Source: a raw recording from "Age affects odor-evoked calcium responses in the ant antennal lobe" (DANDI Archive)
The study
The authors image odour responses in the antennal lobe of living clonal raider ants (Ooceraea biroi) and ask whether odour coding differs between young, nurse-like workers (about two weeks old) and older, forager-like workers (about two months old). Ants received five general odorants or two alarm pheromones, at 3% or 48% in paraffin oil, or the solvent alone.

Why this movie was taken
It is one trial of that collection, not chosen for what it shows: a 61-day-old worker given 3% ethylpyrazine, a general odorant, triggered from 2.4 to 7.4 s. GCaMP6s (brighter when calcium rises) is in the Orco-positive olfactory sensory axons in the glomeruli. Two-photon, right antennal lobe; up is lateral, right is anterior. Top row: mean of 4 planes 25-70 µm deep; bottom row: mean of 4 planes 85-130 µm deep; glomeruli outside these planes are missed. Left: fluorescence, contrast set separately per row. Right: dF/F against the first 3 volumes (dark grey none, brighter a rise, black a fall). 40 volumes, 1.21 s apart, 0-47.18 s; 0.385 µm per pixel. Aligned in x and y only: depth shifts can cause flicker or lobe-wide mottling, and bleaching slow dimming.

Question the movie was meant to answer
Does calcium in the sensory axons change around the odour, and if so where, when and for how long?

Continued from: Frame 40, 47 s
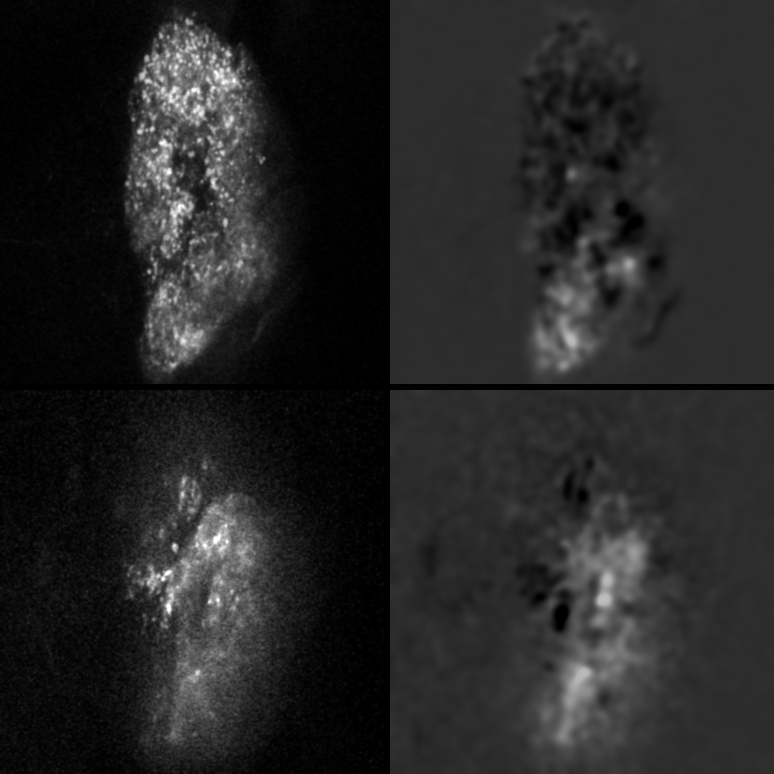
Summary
Olfactory sensory neurons in the ant's antenna send Orco-positive axons into antennal-lobe glomeruli, where spikes admit calcium that drives transmitter release and brightens GCaMP6s. In related systems, neurons sharing a tuning receptor converge on one glomerulus, so the set of active glomeruli can represent an odour.

At rest, terminals outlined the lobe without a clear glomerular rise. During the trigger (2.4-7.4 s), most inputs stayed quiet; two early candidates were probably depth shifts. One deep anterolateral glomerulus brightened faintly at 8 s, clearly by 10 s, peaked near 13 s at almost 60% above baseline, and declined slowly to about 30% at 30 s. Its receptor neurons probably kept firing, though slow calcium clearance is possible.

At 31 s, and again at 35-36 s, deep and then medial neuropil brightened abruptly. The tissue also shifted, as the outside fibre and the speckle pattern show. But the medial rise stayed high at 38-41 s while the lobe returned most of the way, so calcium entering many medial terminals probably contributed. The glomerulus remained recognisable to 47 s, at an uncertain level.

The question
The movie answers mostly. Calcium very probably rose in the sensory axons of one deep anterolateral glomerulus, becoming clear about 2-3 s after the trigger ended and lasting at least to 30 s. The 10-13 s frames show it developing in place, and the 18 s frame shows it compact and sustained while its neighbours do not rise with it.

Ethylpyrazine probably caused it: in a second 3% ethylpyrazine trial of this ant the same site rose at the same delay and stayed raised to the end, and in a propionic acid trial it did not. Odour arrival at the antenna is not shown, and there is no solvent trial. Of two other ants given the same odour, one showed a late, prolonged deep spot and one showed none. The end of the response is unknown, because the broad rise and displacement from 31 s (see 31, 36 and 47 s) overlap it. No shallow glomerulus responded convincingly before that, but unsampled planes could hold others.

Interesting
1. The glomerulus's calcium outlasted the trigger by more than 20 s. Its receptor neurons may fire persistently, odour may linger, or terminals may hold calcium. In flies, olfactory axons often respond after the odour or beyond it (PMC5960692), and terminal calcium stays high while firing adapts (PMC6581506). I am fairly confident of the duration, not of the cause. Solvent trials, a photoionisation detector at the antenna and single-sensillum recordings would separate these.

2. Medial and deep neuropil rose broadly 24-29 s after the trigger ended. The ant's second trial shows a similar rise about 19 s after the trigger, fading over some 10 s, with its lateral strands almost unchanged. That favours real calcium, perhaps from spontaneous activity, body movement or delayed arousal, with displacement added here. I am moderately sure of calcium; any link to odour is speculation. Filming the body and imaging a calcium-insensitive marker across odour and solvent trials would test it.

3. The active patch sometimes extended medially (16-30 s), and a small spot beside it persisted from 38 s. These may be parts of one arbour or a second, similarly tuned glomerulus. I am unsure, since depth changes could produce both. Finer depth sampling, three-dimensional alignment and anatomical reconstruction of glomeruli would decide.

